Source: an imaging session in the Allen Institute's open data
# Across the floor of layer 4: three kinds of behaviour in 80 micrometres of visual cortex

In this mouse the microscope happened to straddle a boundary. At the top of the imaged slab of primary visual cortex, most neurons are small and crowded, as in layer 4. At the bottom, only 80 µm lower, they are large pyramidal cells, as in layer 5. Both populations were recorded together, so they saw the same pictures through the same eye in the same state of arousal.

They behaved very differently. A third of the deep cells answered a repeated film in much the same way every time, against one in a hundred of the upper cells. Running raised the activity of typical cells on either side of the boundary by 70 to 90%, but by only about 30% in a thin sheet at the boundary itself. And several dozen cells, most of them deep, stayed nearly quiet through gratings, photographs and film, then became intensely active when small spots appeared.

## The circuit and the experiment

In the textbook scheme, layer 4 receives the main visual input from the thalamus and passes it up to layers 2 and 3. Layer 5 gathers input from all of these, and some directly from the thalamus. It sends the result to other cortical areas and to targets such as the striatum and superior colliculus. The two layers are thus near the entrance and the exit of the local circuit, although they touch.

The mouse was an adult female whose excitatory neurons made GCaMP6s, a protein that brightens when a cell fires. She watched a screen for an hour with her head fixed, free to run and with no task. She saw drifting gratings, either filling the screen or confined to a patch 30° wide, and scattered light and dark spots. She also saw photographs flashed about three times a second, a 30-second film shown 30 times in two blocks, and five minutes of plain grey.

Six planes, from 338 to 418 µm deep, were each imaged six times a second. Many cells showed up in several planes, and the 1,673 outlines came down to about 1,011 separate neurons. "Activity" below means firing as inferred from brightening, after removing the glow of the surrounding fibres. That glow reached half its peak about 0.2 seconds after a grating appeared.

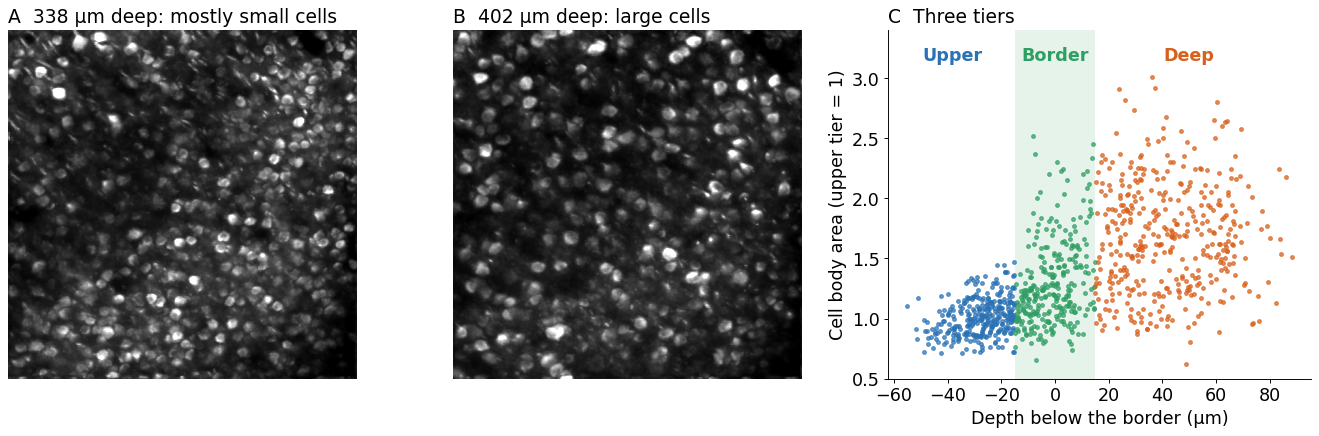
Cell bodies grow gradually larger across a tilted surface about 360 µm down, which drops some 70 µm from one corner of the field to the other. I call this surface the border; its position comes from cell size alone. It defines an upper tier of 318 cells, a border tier of 293 cells within 15 µm of it, and a deep tier of 400 cells. Deep cell bodies cover 1.7 times the area of upper ones. The upper tier is very probably the bottom of layer 4 and the deep tier the top of layer 5, but no molecular marker confirms this.

The standard properties of visual cortex were all present. Of all cells, 69% distinguished among gratings and 58% among the photographs. For 45%, the spots revealed a receptive field, the small region of the screen that drives the cell. These fields shifted in an orderly way across the tissue.

## Deep cells repeat the film; upper cells seldom do

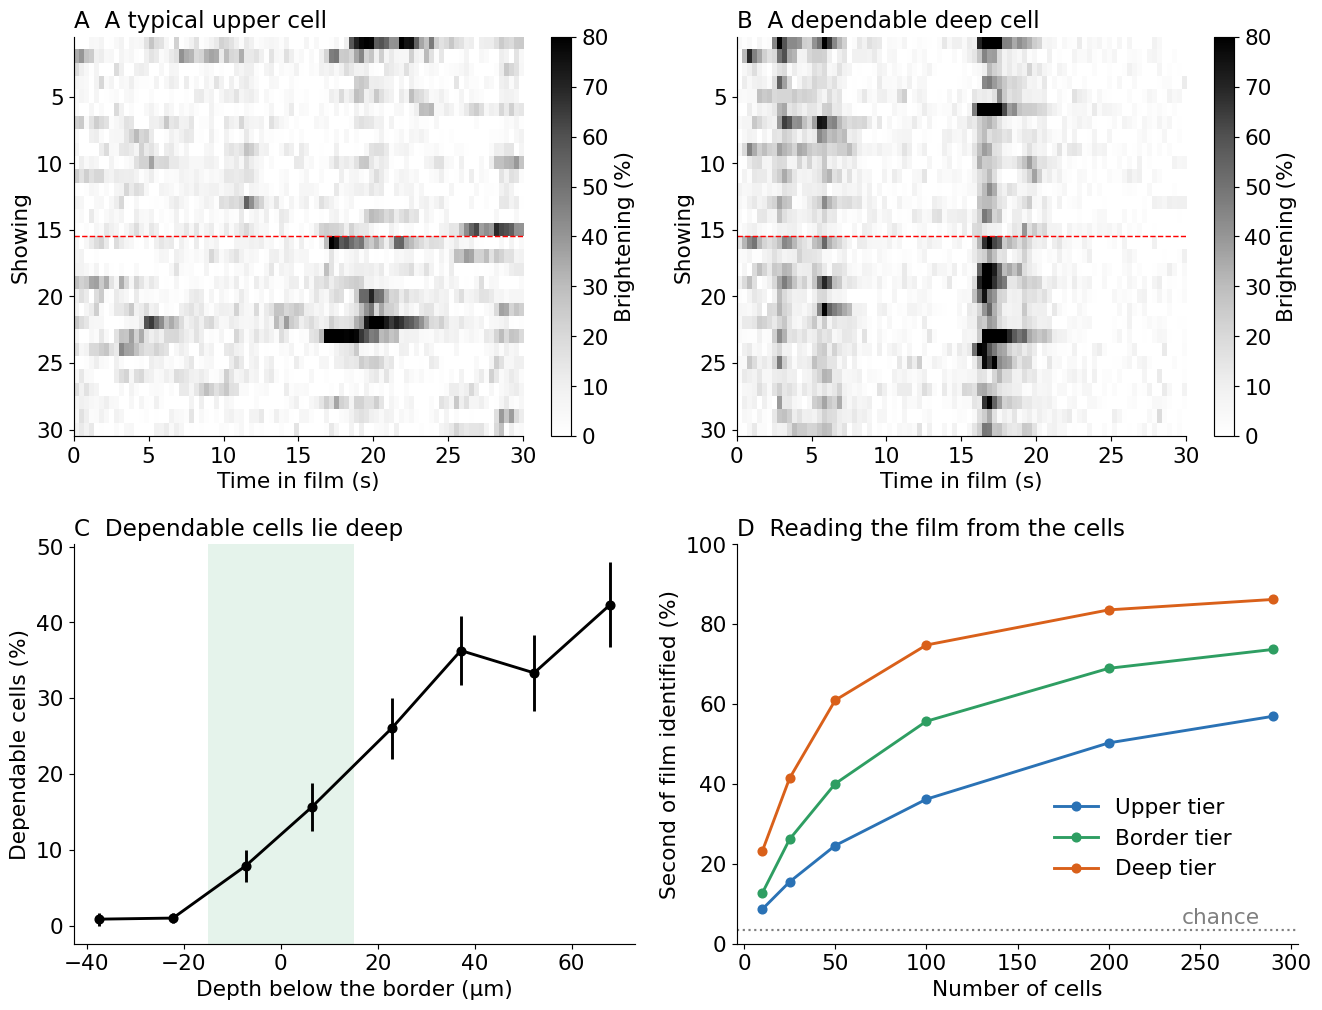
Panels A and B show two cells with equally clear signals, one row per showing, with a dashed line between the two blocks. The upper cell fires strongly but occasionally, and at loosely constrained times. The deep cell marks the same moments again and again.

Call a cell dependable if more than 30% of the variation in its activity repeats from one showing to the next. Only 3 of the 318 upper cells were dependable. At the border 11% were, and in the deep tier 34%. The Institute's own activity estimates, which remove less of the glow, give lower shares in the same order: 0%, 3% and 14%. The typical dependable cell was strongly active for about one second of the film, and it responded at its favourite moment on 93% of showings. The typical deep cell did so on about a third of showings, and the typical upper cell on 13%.

The deep tier therefore says much more about the film. From 100 deep cells, the current second of the film could be identified 75% of the time, using patterns learned in the other block. From 100 upper cells the figure was 36%, and chance is 3%. Fifty deep cells did about as well as 290 upper cells.

Large cells are easier to image, but that does not account for the gap. Among cells of similar signal quality, 1% of upper and 32% of deep cells were dependable. Among cells looking at the same part of the screen, the figures were 2% and 31%. Eye movements mattered, though. When the eye met the same moment of the film from very different positions, the typical upper cell lost three quarters of its repeatability and the typical deep cell about 40%. Yet even with gaze closely matched, only 3% of upper cells were dependable, against 37% of deep cells.

Upper cells are not simply erratic. With whichever size of grating suited them better, 24% met the same standard, not far below the 33% of deep cells. Nor is dependability a general virtue of certain deep cells: their repeatability for the film barely predicted that for photographs (correlation 0.13).

The likely mechanism is pooling. A layer 4 cell that needs a particular edge in a particular place will often be missed by a film, especially when the eye wanders. A layer 5 cell that sums many such inputs can respond whichever of them happen to fire. Its greater tolerance of gaze shifts fits that account. Bursting may contribute too. Calcium signals are known to exaggerate bursts and under-report isolated spikes (Siegle and colleagues, 2021, eLife), so upper cells could be sending regular single spikes that went unseen.

## Running amplifies vision, by an amount particular to each cell

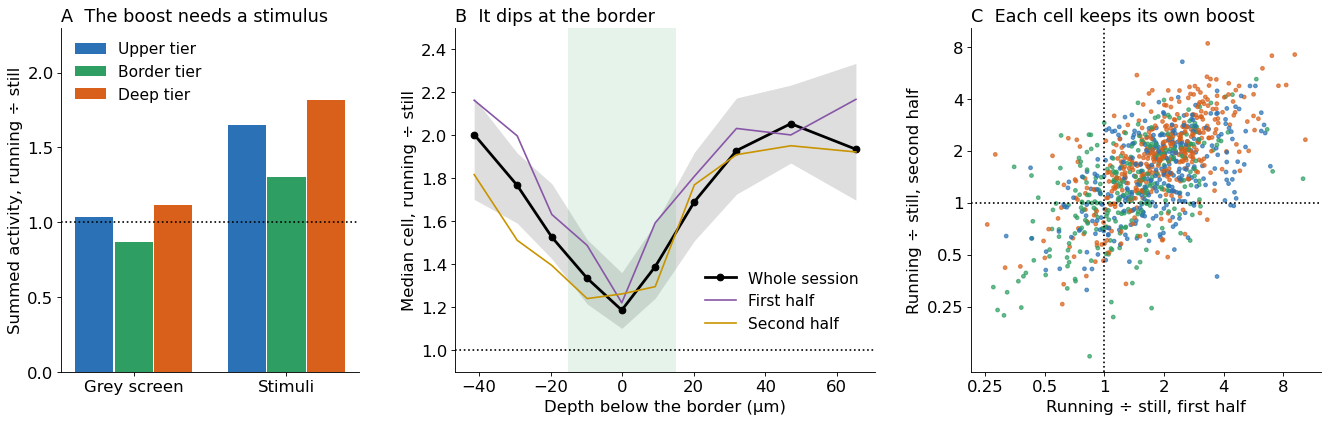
The mouse ran about 14% of the time, in short bouts. With the kind of stimulus matched, total activity was 1.6 times higher during running than at rest, ranging from 1.4 times for gratings to just over twice for photographs. Running significantly boosted 54% of cells and more than doubled the activity of 35%. It suppressed about 4%, little more than the 2.5% expected by chance.

The size of the boost was a lasting trait. A cell's boost in the first half hour predicted its boost in the second, with a correlation of 0.60 (panel C). It carried over more weakly between kinds of stimulus, with correlations of 0.24 to 0.43. The boost grew with speed and then levelled off. Within the same stimulus blocks, a shuffle of 1 to 3 cm/s raised total activity 1.2-fold and a walk of 3 to 10 cm/s raised it 1.4-fold. A run of 25 to 50 cm/s gave 1.7-fold, and faster sprints added nothing. When the mouse sat still, a wide pupil went with just 14% more activity than a narrow one.

In front of the grey screen, running did little. Total activity was 1.01 times the resting level of the whole block (panel A), or 1.2 times that of the rest around each bout. Movement therefore seems to multiply visual drive while supplying little drive of its own. Other work attributes such gain to neuromodulators and to changes in local inhibition, which could bring cells nearer to threshold without firing them. Pakan and colleagues (2016, eLife) likewise found excitatory cells little affected by running in darkness. However, their layer 2/3 cells were boosted on a grey screen almost as much as by gratings. The cells here may need real contrast, but that rests on only 43 seconds of running on grey.

## A thin sheet at the border gets much less of the boost

The boost did not change steadily with depth (panel B). The median cell's activity rose 1.7-fold in the upper tier and 1.9-fold in the deep tier, but only 1.3-fold in between. At the very centre of that band the rise was 1.2-fold. The border tier held 29% of the cells but 22 of the 37 that running significantly suppressed.

The trough appeared in both halves of the session. Border cells gained less than deep cells in 30 of 31 running bouts, and less than upper cells in 25. One faulty imaging plane cannot explain it, because the tilted border cuts through several planes and the trough followed it. In the top plane, border cells gained 1.4-fold and their upper-tier neighbours 1.9-fold. In the third plane, border cells gained 1.3-fold and their deep-tier neighbours 1.8-fold. The trough also remained among cells of equal signal quality, and when only large calcium transients were counted.

Border cells were not visually sluggish. They were the most likely to have a receptive field mapped by the spots: 54%, against 39% above and 43% below. They also fell behind on the grey screen, where running lowered their activity by about 15% (panel A). Running may therefore damp these cells whatever is on view, although a contribution from the brain shifting under the microscope is not fully excluded.

Two things call for caution. The trough was not predicted in advance, and the width of the border tier was chosen after it was seen. And its upper wall depends on how activity is estimated. With the lighter correction in the Institute's own estimates, the three tiers gained 1.4, 1.3 and 1.7-fold, and the summed activity of the upper and border tiers rose equally. The contrast between border and deep cells is the firmer result.

Anatomy offers a candidate explanation. Electron microscopy of mouse primary visual cortex has revealed a distinctive population in a strip about 50 µm thick just above layer 5, with similar cells in uppermost layer 5 (Weis and colleagues, 2025, Nature Communications). Their lower dendrites avoid layer 5, and their main dendrite lacks a tuft. Tufts near the cortical surface are where pyramidal cells collect much of their long-range input, including signals about movement. My guess is that the weakly boosted sheet corresponds to these cells. This session shows no cell's dendritic tree, so the match is one of position only, and a loose one: a strip that thick would also take in much of the strongly boosted upper tier.

## Some cells work mainly for one kind of stimulus

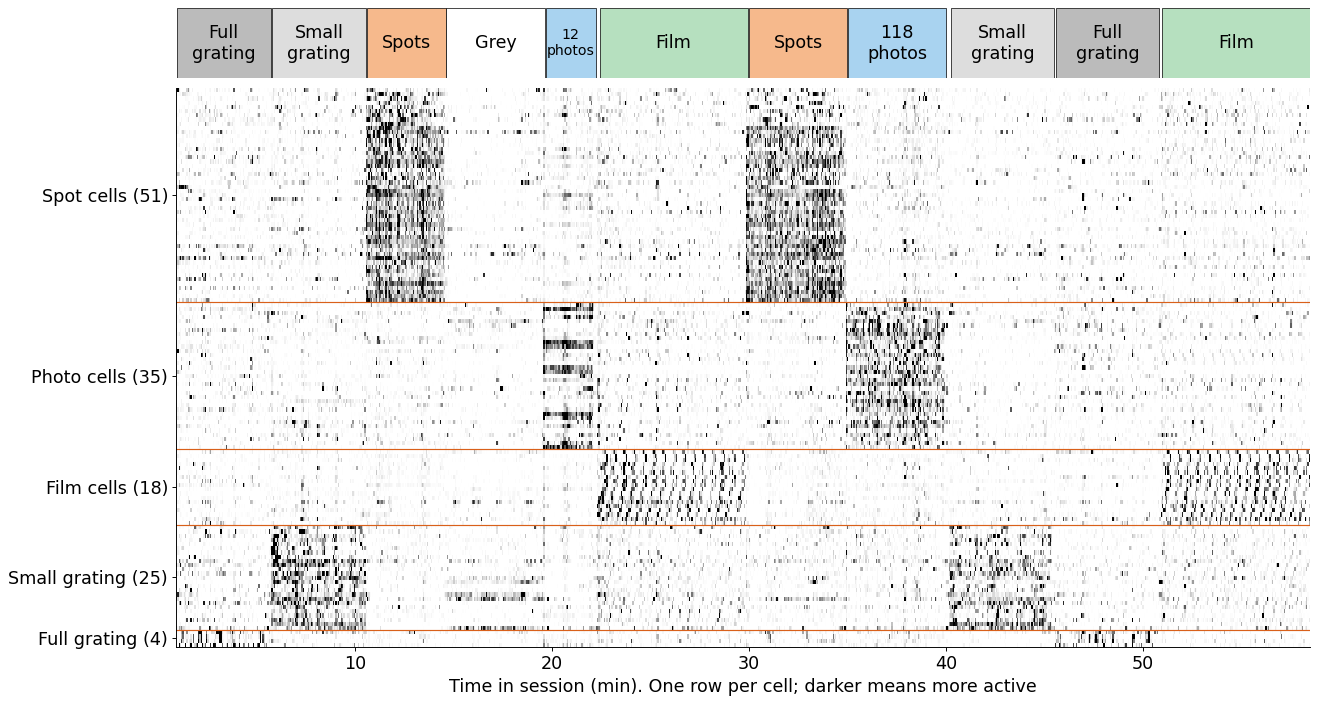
The population as a whole preferred flashed stimuli. With the mouse at rest, spots and photographs each raised activity to about 2.5 times its level on grey. The film raised it 1.7-fold and the blocks of gratings 1.5 to 1.8-fold. About six small spots on an otherwise empty screen thus drove this tissue as hard as a whole photograph.

Behind these averages were 133 specialists, cells at least three times more active for one kind of stimulus than for any other. They made up 5% of the upper tier, 11% of the border tier and about 22% of the deep tier. They are the far end of a continuum, and only about 2% of all cells clear the same bar in the Institute's estimates. The figure shows them switching on and off with the blocks. The two sets of photographs recruited partly different cells, as expected if those cells need particular pictures.

The largest group was the 51 spot cells, of which 30 were deep and only 6 upper. They were typically five times more active during spots than during their next best stimulus. Their average activity during spots was about four times their response to their single best grating. These ratios roughly halve in the Institute's estimates, but all 51 still preferred spots. The preference also lasted. Of 63 cells picked as spot specialists from the first half of the session alone, 57 again preferred spots in the second half, compared with 27% of cells in general.

Of the 51 spot cells, 49 had a compact receptive field. Nearly half of those answered both light and dark spots, compared with 8 to 21% of other mapped cells, although stronger signals make a second response easier to detect. Eighteen had fields centred inside the grating patch, and even they were seven times more active during spots than during the patch.

These cells behave like detectors of small things that suddenly appear. The probable mechanism is an excitatory centre with a surround so suppressive that even a 30° pattern shuts the cell down. A need for abrupt onsets cannot be the whole story, since the photographs flashed at the same rate. Whether they report small objects to the superior colliculus, as some layer 5 cells could, is a guess.

## Upper cells prefer a small grating, and the deep tier is harder to judge

Among upper cells that distinguished gratings, 58% responded at least twice as strongly to the patch as to the full screen, and 16% did the reverse. Deep cells leaned the other way: 29% favoured the patch and 48% the full screen. These figures are for the mouse at rest, with the two sizes shown in separate blocks.

A weaker response to a larger stimulus is called surround suppression. Other work traces it partly to the retina and thalamus and partly to cortical inhibitory cells that pool activity over a wide area. Strong suppression in the upper tier would also help to explain its poor showing with a film that covered far more than the patch.

Part of the difference between tiers is an accident of aim, however. The receptive fields of upper cells lay a median of 13° from the centre of the patch, and those of deep cells 22°, so the patch often missed the deep cells. Among cells with fields centred inside it, a difference remained: 63% of 62 upper cells strongly favoured the patch, against 34% of 32 deep cells. But allowing for each cell's place in the overall map of visual space removed about two thirds of the gap. Strong suppression in the upper tier is well supported. How much weaker it is in the deep tier remains uncertain.

## Preferences hold still while response strength moves

Over the hour the mouse's eyelids narrowed by about a third and her pupil shrank. Resting activity during full-screen gratings fell by 16%, and during the patch by about 30%. What the cells preferred hardly changed. Among 206 clearly oriented cells, the preferred orientation moved by a median of 6° across 45 minutes, about as much as between two random halves of the same trials. Of 159 cells that were dependable in the first film block, 92% peaked within a second of the same moment in the second block. Of 157 cells with clear receptive fields in both spot blocks, 93% kept their peak within one spot's width, where about half would by chance. Weakly driven cells were too noisy to judge so finely, but their film responses also matched about as well between blocks as within them.

Response strength often surged when a new kind of stimulus began. The first showing of the film evoked about twice the usual activity, though the mouse was aroused and running for part of it. When the film returned after a 21-minute break she sat motionless, with a pupil no wider than usual, and the first showing still evoked 1.6 times the activity of later ones. The excess lasted some 25 seconds. By the next showing it had gone.

This need not be a trace of having just seen the film. The four blocks of spots and small gratings, which followed no repeating sequence, also opened with half a minute of resting activity at 1.3 to 1.9 times its later level. The photograph blocks did not. And the responses of dependable cells at their favourite moments, which should tire most with repetition, were only 1.2 times larger when the film returned. The surge thus looks like a broad reaction to a change of stimulus. It could come from general adaptation, such as depression of newly busy synapses, or from a form of alertness that the pupil misses.

## Very few active cells ignore everything

Gratings alone would have left 310 cells, nearly a third, looking unresponsive. But 93% of those followed the spots, the photographs or the film. Only 23 cells, about 2%, showed no consistent preference within any stimulus set. Many of the weakest responses could be borrowed from surrounding fibres. Under a deliberately severe correction for that, the unresponsive share rose to about a tenth, and it was higher above the border than below.

The 23 cells were not silent. They produced a median of 35 large calcium transients in the hour, against 65 for other cells, and running boosted nine of them. They tended to be small and to give weaker signals. The simplest reading is that they are ordinary selective cells whose trigger was never shown, or whose responses were too slight to see. Neurons that never fired would mostly have escaped detection altogether, so these percentages describe the active population of one patch of cortex in one mouse.

